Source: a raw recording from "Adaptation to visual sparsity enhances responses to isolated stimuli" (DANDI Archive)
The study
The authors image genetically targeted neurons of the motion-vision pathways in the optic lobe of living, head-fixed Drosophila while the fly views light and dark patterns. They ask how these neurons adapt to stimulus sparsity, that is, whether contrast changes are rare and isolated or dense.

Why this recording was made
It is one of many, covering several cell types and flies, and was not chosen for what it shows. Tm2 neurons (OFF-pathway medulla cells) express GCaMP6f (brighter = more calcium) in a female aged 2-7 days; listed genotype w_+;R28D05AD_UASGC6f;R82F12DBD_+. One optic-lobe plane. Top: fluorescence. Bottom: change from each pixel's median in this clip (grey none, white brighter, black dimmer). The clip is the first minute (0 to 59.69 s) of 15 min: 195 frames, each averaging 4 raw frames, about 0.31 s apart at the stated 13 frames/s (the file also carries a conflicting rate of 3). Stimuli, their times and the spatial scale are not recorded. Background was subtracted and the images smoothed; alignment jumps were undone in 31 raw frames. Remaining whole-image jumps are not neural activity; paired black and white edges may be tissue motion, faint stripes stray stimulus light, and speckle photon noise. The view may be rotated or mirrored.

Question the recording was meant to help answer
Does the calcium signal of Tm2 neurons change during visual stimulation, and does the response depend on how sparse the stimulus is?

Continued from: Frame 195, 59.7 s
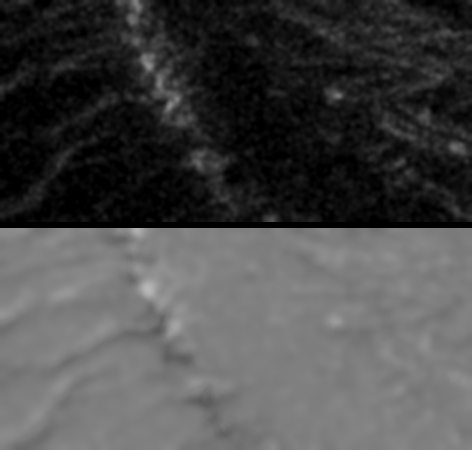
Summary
Tm2 neurons carry light decrements through the fly's OFF motion pathway. From other work, lamina neuron L2 drives them, darkening depolarizes them, calcium enters, and their terminals excite T5 dendrites in the lobula (PMC6338461, PMC12548851). Here, GCaMP6f marks an oblique band of Tm2 arbors from neighbouring columns, with neurites joining it.

From about 4 to 17 s the band pulsed seven times, roughly every 2.1 s, with later peaks near 8.6, 10.8, 12.6, 14.8 and 16.9 s. The pulses then stopped and only small fluctuations followed until about 27 s. The strongest event began in the upper columns at 28.0 s, reached the lowest visible ones by 28.6 s, and had largely cleared by 29.5 s. A weaker wave ran the other way, from the lowest columns at 38.2 s to the middle ones by 38.5-38.8 s. One middle process was then very bright at about 41-43 s. Brief, modest gains came at 54.8, 58.8 and 59.7 s. Tissue movement accompanied many changes, including most of the later pulses, and the plane had clearly changed by about 44 s.

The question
The movie answers the first part with fair confidence and the second not at all. Tm2 calcium changes, and probably in response to vision. Its pulses and its two travelling responses fall within about a second of similar events in another Tm2 fly and a Tm1 fly recorded over the same minute, and an Mi1 fly shares the pulses. Movement does not explain this agreement: the whole band dims at 7.7 s without displacement, and in the other Tm2 fly the pulses come with little movement. What was shown remains unknown; repeated flashes followed by moving edges are a guess. Depth shifts and display saturation make response sizes unreliable. No frame can be assigned to sparse or dense contrast, so dependence on sparsity cannot be tested. The weak signals after 44 s are not evidence of adaptation, because the plane had moved while the other flies still responded.

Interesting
First, calcium travels along the band in opposite directions at 28 and 38 s, as if edges crossed the visual field each way. I am fairly confident of both orders, because two other flies show the same reversal, but less sure of the stimulus. Stimulus records and each column's receptive field would test it.

Second, the tissue shifts repeatedly in step with the later pulses, and the upper columns often brighten 0.3-0.6 s before the others. The fly may move with the stimulus, or the image alignment may be disturbed by it. My confidence in the upper lead is moderate to low. A calcium-insensitive red marker would separate movement from calcium.

Third, the junction process in the middle columns stays bright from 40.9 to 43.1 s, longer than one brief GCaMP6f transient should last. Sustained depolarization or a bright process held in a shifted plane could explain this; I have low confidence in either. Volumetric imaging with the same red marker, in darkness and during prolonged OFF steps, would distinguish them.

